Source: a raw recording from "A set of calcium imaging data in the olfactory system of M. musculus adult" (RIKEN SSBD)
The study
In vivo two-photon GCaMP imaging of the adult mouse olfactory system (sensory neuron cell bodies, their axon terminals in glomeruli, mitral/tufted cells), comparing activity during nasal airflow and during odors at several dilutions.

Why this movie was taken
One recording of many in an odor series, not chosen for what it shows, so it may be uneventful. A living, tracheotomized mouse expresses the calcium indicator GCaMP3 in mitral/tufted cells of the olfactory bulb (dendrites in glomeruli, inferred). Odor: ethyl hexanoate 1:100 (from the file label) for 12 s; onset about 55 s, so offset about 67 s, inferred, not recorded. Artificial sniffing, one cycle per 0.6 s (inferred). Both panels show the same 366 x 24 µm strip, about 0.66 µm per pixel. Top, gray: fluorescence. Bottom: dF/F against the mean of 48-53 s: black no change, red +30%, yellow +80%, white +150% or more, blue -25%, cyan -50%. 276 frames, 0.101 s apart, each the mean of 3 scans, from 48.0 to 75.8 s of 81 s. Blurred; detector offset not subtracted; no motion or bleaching correction, so shifts or fading can mimic dF/F changes.

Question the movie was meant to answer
Does fluorescence in the strip change around the odor exposure or with the sniff cycle and, if so, where, when and in which direction?

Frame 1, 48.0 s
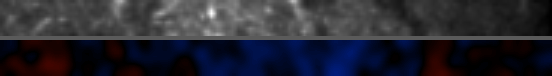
The strip crosses neuropil of the olfactory bulb, where mitral and tufted cells, the bulb's output neurons, carry GCaMP3. Each normally sends its main dendrite into one glomerulus, where axons of sensory neurons sharing one odorant receptor release glutamate onto it, while periglomerular and other interneurons inhibit it. Depolarization and spiking let calcium in and brighten GCaMP3; suppression of ongoing firing can dim it. The mottled fluorescence, with a brighter central territory, small bright spots and darker gaps, fits dendritic tufts packed in glomeruli, with the gaps probably borders or vessels, though no glomerular outline is certain.

Because the mouse breathes through a tracheal tube, the imposed sniffs alone draw air through the nose. From other work, airflow by itself can drive sensory neurons mechanically and pace the bulb. Ethyl hexanoate, due at about 55 s, tests what odor adds to or removes from that activity.

For now the cells are in their pre-odor state. Fluorescence is slightly below the baseline mean across the brightest territory and its neighbour, and slightly above it in a few flanking patches. These shallow differences could be one phase of the sniff cycle, spontaneous activity, noise or slight tissue movement; one frame cannot separate them.

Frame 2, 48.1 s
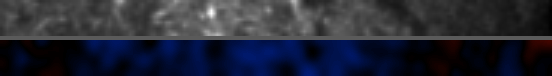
The mitral and tufted cells are still in their pre-odor state, and no distinct response has appeared. The central dendritic territory stays slightly below its baseline mean for a second frame. That makes independent pixel noise a less likely explanation there, and the shallow dip now also takes in neuropil on one flank where small patches were at or just above baseline.

Those patches lost their excess within 0.1 s. At body temperature GCaMP3 needs about 0.13 s to lose half its bound calcium [PMC4630588], and a cell usually takes longer to clear it, so such quick local reversals of a few percent are probably noise or slight tissue movement. The broader dip could be a trough between sniff-driven calcium rises shared by neighbouring tufts, but a small focus shift would dim them together too. Only about a sixth of a sniff cycle has passed, so rhythm cannot be judged yet. If airflow paces these cells, the central territory should brighten and dim again about every 0.6 s.

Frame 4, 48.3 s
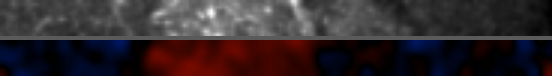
The dendrites in the central territory have probably just taken in calcium together, about 7 s before the odor is due. Within 0.2 s their GCaMP3 fluorescence goes from about 6% below baseline to about 10% above it, a speed the indicator can follow. All parts of the territory gain nearly the same amount in each 0.1 s step, so the calcium rises everywhere at once and no spread is seen.

The rise fills about 115 µm and stops near the dark gap on one side and the bright oblique process on the other, while neuropil beyond stays mostly near or below baseline. That is a plausible width for one glomerulus, whose tufts share input from the same class of sensory neurons. The spots hold their places, so sideways movement is an unlikely cause; a focus shift is less likely than before, though not excluded.

Nasal airflow probably drives this, although a spontaneous burst would look the same. A repeat near 48.8-48.9 s would favour sniff pacing.

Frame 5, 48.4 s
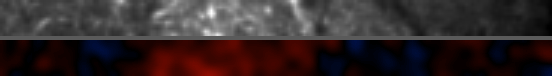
The central dendrites are holding the calcium signal they gained over the last 0.2 s, and the fast rise has levelled off. GCaMP3 stays roughly 10% above baseline across the same territory, slightly less toward the oblique process, and the edges have not moved outward. This looks like the top of a brief shared transient. Fresh calcium entry has probably slowed, while calcium already bound to the indicator keeps it bright.

Persistence in one place separates this territory from the flanks, where weak patches again change sign within 0.1 s and so look like noise. It also makes a single-frame flicker unlikely, though a sustained focus shift could still contribute.

From other work, glutamate spillover and electrical coupling between the tufts of one glomerulus help its mitral and tufted cells act together, which would suit a shared, bounded rise. Whether airflow triggered it remains open: sniff pacing predicts dimming over the next few frames, then another rise.

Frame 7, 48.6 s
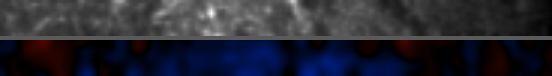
The central dendrites have lost the shared signal they gained at 48.3 s and are back in a trough, still well before the odor is due. Their GCaMP3 falls from about 10% above baseline to about 5% below it in 0.2 s. From trough to peak to trough took about 0.6 s, as sniff pacing predicts, but one cycle cannot establish a rhythm. Because the baseline averages peaks and troughs, this dip need not mean active inhibition.

The fall is quick but not impossible for the indicator, which at body temperature loses half its bound calcium in about 0.13 s [PMC4630588]. Calcium must therefore have stopped entering and been cleared promptly. The neuropil beyond the oblique process runs through a weaker cycle, from about 6% below baseline up to baseline and back, peaking about 0.1-0.2 s later. It may be a neighbouring glomerulus paced by the same airflow. A small focus shift, perhaps from the mouse's own breathing or pulse, could also contribute, although it should not affect the two territories at different times. Another rise confined to the central territory near 48.9 s would favour airflow-driven dendrites, though breathing at a similar rate could mimic it.

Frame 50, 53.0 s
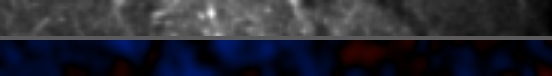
The central mitral and tufted dendrites keep a steady calcium rhythm through the pre-odor period, probably one rise per imposed sniff. Since 48.6 s their GCaMP3 has peaked seven more times, from 49.0 to 52.5 s, about every 0.6 s. The peaks reach about 10% above baseline at first and only 2-5% later, with troughs of 5-11% below. This meets the repeat I asked for at 48.3 s and makes a single spontaneous burst unlikely, though the animal's own breathing at the same rate could match it. The rhythm is strong only between the dark gap and the oblique process and falls off sharply at both, which suits one glomerulus better than a shared focus shift.

The neighbouring neuropil beyond the oblique process cycles more weakly and, in the latest cycle, later. It rises with the central dendrites at 52.5 s but stays above baseline through 52.9 s, fading at 53.0 s, while they are already low. The two probably belong to different glomeruli, whose sensory input or local inhibition lasts for different times. A uniform focus shift explains this poorly, so a calcium contribution is likely, but tilted or uneven tissue movement remains possible.

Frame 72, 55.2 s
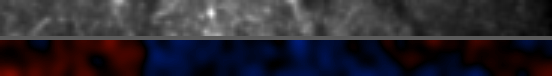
The mitral and tufted dendrites of the central territory have gone through another brief shared calcium cycle, and neuropil across the dark gap is now brightening as they dim. Central GCaMP3 sits 5-10% below baseline from 54.6 to 54.8 s, rises to about 6% above it at 55.0 s, and is slightly below again by 55.2 s. This peak comes eleven 0.6 s periods after the one at 48.3-48.4 s, with a peak in every period between, so the rhythm has not slipped and fits the imposed sniffs well.

The neighbour beyond the oblique process stays at or below baseline this time, so its rises do not accompany every central one.

The neuropil across the gap, near baseline at 55.1 s, is about 5% above it at 55.2 s, up to a sharp border. Opposite changes across that border suggest separate glomeruli and argue against a uniform focus shift. The odor is due about now, so its sensory input may be starting there, but the rise is still no larger than this neuropil's own pre-odor fluctuations. A response should outlast one sniff or grow.

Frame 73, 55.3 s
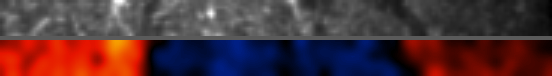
The mitral and tufted dendrites across the dark gap are now taking in much more calcium, probably the first odor response in the strip. Their GCaMP3 jumps from about 5% to about 33% above baseline in 0.1 s, well beyond the pre-odor cycles, and reaches about 50-60% in a bright process near the border. The onset fits ethyl hexanoate reaching sensory neurons that feed this glomerulus, with glutamate depolarizing its tufts together.

The rise fills some 95 µm of the strip and still stops at the same sharp border, supporting separate glomeruli. At the opposite end, neuropil beyond another dark band gains about 10-15%, a weaker or slower input.

The central dendrites and their neighbour stay slightly below baseline, no deeper than in earlier troughs, so lateral inhibition cannot be told from sniff phase. Processes hold their places, and movement alone poorly explains so large a bounded rise. Persistence beyond one sniff is the remaining test.

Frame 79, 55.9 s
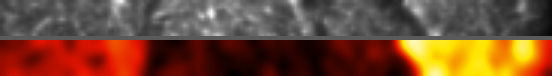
The odor is now probably driving at least three groups of mitral and tufted dendrites, each with its own timing. Those across the dark gap peak near 50% above baseline at 55.4 s, fall to about 10-15% by 55.8 s, then rise again at 55.9 s, about one 0.6 s sniff after their first rise. They probably receive a burst of sensory input with each inhalation, and local inhibition may shorten it.

The dendrites at the opposite end climb from 10-25% to about 80%, with brighter processes above 100%, and stay high through that trough. Their input was later, not weaker. Sustained firing, or calcium clearing too slowly between sniffs, could hold them up.

The central dendrites, with the oblique process, reach about 25-30% at 55.6 s, twice their pre-odor peaks, then return almost to baseline. Their earlier dip was therefore probably a sniff trough rather than lateral inhibition. The neighbour beyond gains less than 10%, within its pre-odor range. Such staggered, bounded changes make tissue movement an unlikely main cause.

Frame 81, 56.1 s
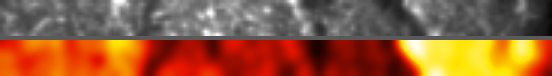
The second odor sniff is now recruiting the mitral and tufted dendrites in the same order as the first. Those across the dark gap go first: their GCaMP3 climbs from about 25% to above 40% above baseline by 56.0 s, then slows near 47%, with the bright process near the border at about 65%. The central dendrites barely move until 56.0 s, then jump to about 20-25% by 56.1 s. This passes the persistence test I set at 55.3 s, and the similar second peak shows no clear adaptation yet.

The central rise keeps the timetable of the pre-odor cycles, with peaks at 55.0 and 55.6 s and the next due at 56.2 s. Odor has therefore probably enlarged an airflow-paced input there, while the earlier group may receive sensory neurons that respond sooner to ethyl hexanoate.

The neighbour reaches only about 15%, barely above its pre-odor range. The opposite end edges up from an already high level, consistent with sustained firing or slow calcium clearance.

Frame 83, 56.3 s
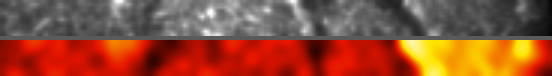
The neighbour beyond the oblique process has now joined the odor response, completing a staggered volley within this sniff. Its dendrites climb from about 15% above baseline to about 20% at 56.2 s and 25% at 56.3 s, clearly past their pre-odor range. Meanwhile the dendrites across the dark gap fall from near 50% to about 25%, and the central ones peak near 30% at 56.2 s, 0.6 s after their last peak, then begin to dim.

The neighbour also outlasted the central dendrites at 53.0 s, so its lag may be a property of its circuit, such as slower sensory neurons or later inhibition, and not of the odor alone. One group rising while another falls again argues against a focus shift.

The opposite end slips from about 85% to 70%, with its brightest processes still higher. Its input probably weakens between sniffs too, but calcium has little time to clear.

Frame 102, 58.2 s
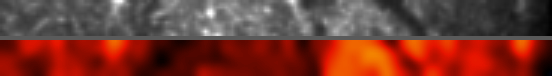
The odor response has redistributed among the glomeruli about three sniffs on. The neighbour beyond the oblique process has climbed from about 25% above baseline to 45-50% and now stays there through a whole sniff. Its tufts probably integrate slower or prolonged input, with sustained firing or lingering calcium bridging the sniffs. The opposite end has lost height with every sniff, from a peak of about 85% to 73%, 59% and now 51%, and dims to about 25% between peaks. Receptor adaptation, synaptic depression or growing local inhibition could cause that; bleaching alone fits poorly while the neighbour rises. Glutamate input onto mitral and tufted dendrites can itself either adapt or build up over successive inhalations, depending on glomerulus and odor [PMC8059884], so the split may already exist in the excitatory drive.

The other two groups still follow the sniffs with little adaptation. Dendrites across the dark gap peak near 50% at 57.8-57.9 s, and the central ones near 30-35% at 58.0 s, three sniff periods after their 56.2 s peak, before returning to about 10%.

The opposite end now dims clearly within 0.3 s, so its earlier plateau owed more to sustained input, and less to slow clearance, than I suggested at 56.3 s.

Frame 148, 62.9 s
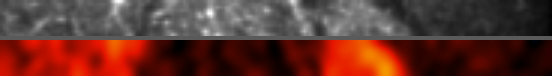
The glomeruli have now split into adapting and persistent responders, although the odor should still be on until about 67 s. The opposite end, once the strongest responder, has lost about nine tenths of its odor-evoked calcium: its peaks fell to about 9% above baseline by 60.9 s and have stayed there. Small pulses from about 0 to 9% still follow each sniff, larger than anything it did before odor, so some sensory drive survives. The central dendrites, which I described as adapting little at 58.2 s, are back near their pre-odor range, their peaks falling from about 32% to 10-13%.

The neighbour beyond the oblique process peaked near 50% at 58.7 s and still holds about 30-40% through the sniff. Dendrites across the dark gap still pulse from about 15% to 40-45%. They rise about 0.1 s before the central ones, so sniff timing survives.

Failing odor delivery or bleaching explains this selectivity poorly. Receptor adaptation, depolarization block of strongly driven sensory neurons, or lateral inhibition from the persistent glomeruli could do so. After prolonged odor in other mice, reduced peripheral input accounted for glomerular habituation [PMC4585128]. The troughs are no deeper than before odor, so active suppression below resting activity is not shown.

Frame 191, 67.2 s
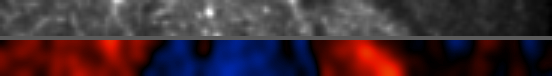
The central dendrites are sinking slowly while their sniff rhythm continues. Their calcium cycle averaged about 3% above baseline around 62.9 s and now averages about 3% below, with troughs of 11-12% below at 66.0-66.7 s and peaks of only about 5% above. The troughs merely match the deepest pre-odor ones, so suppression below resting activity is possible but not shown. The swing is as large as before odor, so airflow probably still drives these cells from a lower floor. Lateral inhibition from active glomeruli or weaker sensory input could lower it, but so could bleaching or focus drift.

The dendrites across the dark gap still climb from about 15% to 40% at 66.9 s, so their odor drive has hardly adapted. The neighbour no longer holds a plateau. It sags about 0.1 s after each of their peaks and recovers before the next, most clearly in the latest cycle, where it falls from about 35% to 15%. Its own late input may fade between sniffs, or the active glomerulus may inhibit it; timing alone cannot decide. The opposite end keeps its small pulses of about 0-10% with each sniff. Odor should be ending, but no clear offset shows yet.

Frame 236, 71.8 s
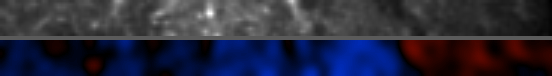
The odor drive has ended at different times in the two persistent responders, and the neighbour has outlasted the others by about 2 s. Dendrites across the dark gap made their last pulse at 66.9 s and were back at baseline by 67.5 s, so odor-driven glutamate release there probably stopped within a sniff. The opposite end's small pulses stopped with them.

The neighbour beyond the oblique process instead brightened, from about 15-20% to nearly 40% above baseline at 67.7 s. It held 25-35% until 68.9 s, strongest on the side toward the dark band, and reached baseline only at about 69.8 s. GCaMP3 unbinds calcium in a fraction of a second, so this is probably continued firing. In other mice, glutamate input to some glomeruli also declines slowly after odorant offset [PMC8059884]. Slow odorant clearance could sustain it, and relief from inhibition could explain the extra rise, but neither is shown. It now lies about 14% below baseline.

The central dendrites are lower too, reaching 19% below at 70.8 s and swinging between about 7% and 17% below in the latest cycle. Lasting suppression, adapted input, bleaching or focus drift remain. The opposite end first dipped about 6% below baseline until 69 s, deeper than ever before odor, then climbed past it to 5-8% above by 71 s. Uniform bleaching cannot explain that reversal.

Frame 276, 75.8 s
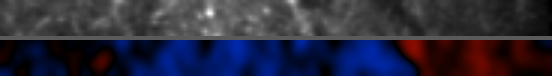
The mitral and tufted dendrites have settled into a post-odor state that differs from the one before odor, about 8 s after the presumed offset. The central dendrites still cycle every 0.6 s, from about 5% below baseline at 75.3 s to about 15% below at 75.6 s, then partly back by 75.8 s. Airflow probably still paces them, but the swing is about a quarter smaller than before odor and the floor has recovered only slightly, so both ongoing activity and the airflow response may be reduced.

Dendrites across the dark gap stay within a few percent of baseline, their pulses gone. The neighbour stays about 12-15% below and the opposite end about 5-10% above, neither clearly following the sniff.

Those steady, opposite offsets meet sharply at the dark band, as tissue or focus drift might produce. Yet three other recordings of this strip show the same late offsets, with brightness similar at the start of each, so random drift and permanent bleaching fit poorly. Lasting suppression of the neighbour and central dendrites, with a rebound at the opposite end, is therefore more likely than one recording suggests. A repeatable blood-volume or tissue change linked to the odor could still mimic it.

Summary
Mitral and tufted dendrites gather in glomeruli, where sensory axons excite them and interneurons probably limit them; GCaMP3 reports the resulting calcium. Before odor, the central dendrites rose every 0.6 s without missing a cycle, swinging by about 8% either side of their mean, probably paced by airflow. At 55.2-55.3 s the dendrites across the dark gap brightened abruptly, then pulsed to 40-50% with every sniff. They made 20 pulses with little adaptation, the last at 66.9 s, and were at baseline by 67.5 s.

The other territories kept their own timing. The opposite end rose to about 85%, lost height with each sniff and kept only small pulses of about 9% after 61 s. The central dendrites pulsed to about 30% early on, then returned to their pre-odor range. Their neighbour joined late, reached 50% at 58-59 s and sagged to 25-35%. It then outlasted the odor: it brightened to nearly 40% at 67.7 s, after the group across the gap had stopped, and reached baseline only at about 69.8 s. Afterward the central dendrites and neighbour lay about 10-15% below baseline, and the opposite end dipped 6%, then rose 5-10% above it.

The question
The movie clearly answers the odor part: fluorescence rises in all four territories. Onset is staggered at 55.3-56.3 s, the response redistributes by 62.9 s, and offset differs by about 2 s between glomeruli. The 12 s of pulsing across the gap match the inferred exposure, and three other recordings of this strip show the same sequence, though no valve trace confirms it.

The sniff part is partly answered. A 0.6 s rhythm is strong in the central dendrites before, during and after odor, and appears across the gap and at the opposite end mainly during odor. Without a flow record or a no-flow trial, its cause stays unproven, and tissue movement may add to the small cycles. Decreases after odor are visible and repeat across recordings, which argues against random drift or permanent bleaching, but active inhibition is not shown.

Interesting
1. The neighbour kept firing, probably, for about 2 s after the others stopped, and it first rose. It had been sagging just after each pulse across the gap, so release from that glomerulus's inhibition is one guess; slowly clearing odorant is another. The delay is certain here and in the three other recordings, the cause is not. Glutamate imaging in the same tuft, with and without local block of inhibition, would separate them.

2. Odor reversed the order of two groups. In the weak airflow rhythm, dendrites across the gap lagged the central ones by about 0.1 s; during odor they led by about 0.1 s, in all four recordings. Odor timing could thus be read against airflow timing. The pre-odor cycle across the gap is only about 2%, so I am moderately sure. Recording airflow while varying odor concentration would test it.

3. The opposite end lost most of its response while the dendrites across the gap kept pulsing. Sensory adaptation, depolarization block or lateral inhibition could do this locally. I am confident of the difference, not the cause. In other mice, glutamate input itself adapts in some glomeruli [PMC8059884], so imaging sensory axon terminals here, across dilutions, would show whether input or bulb inhibition fails.

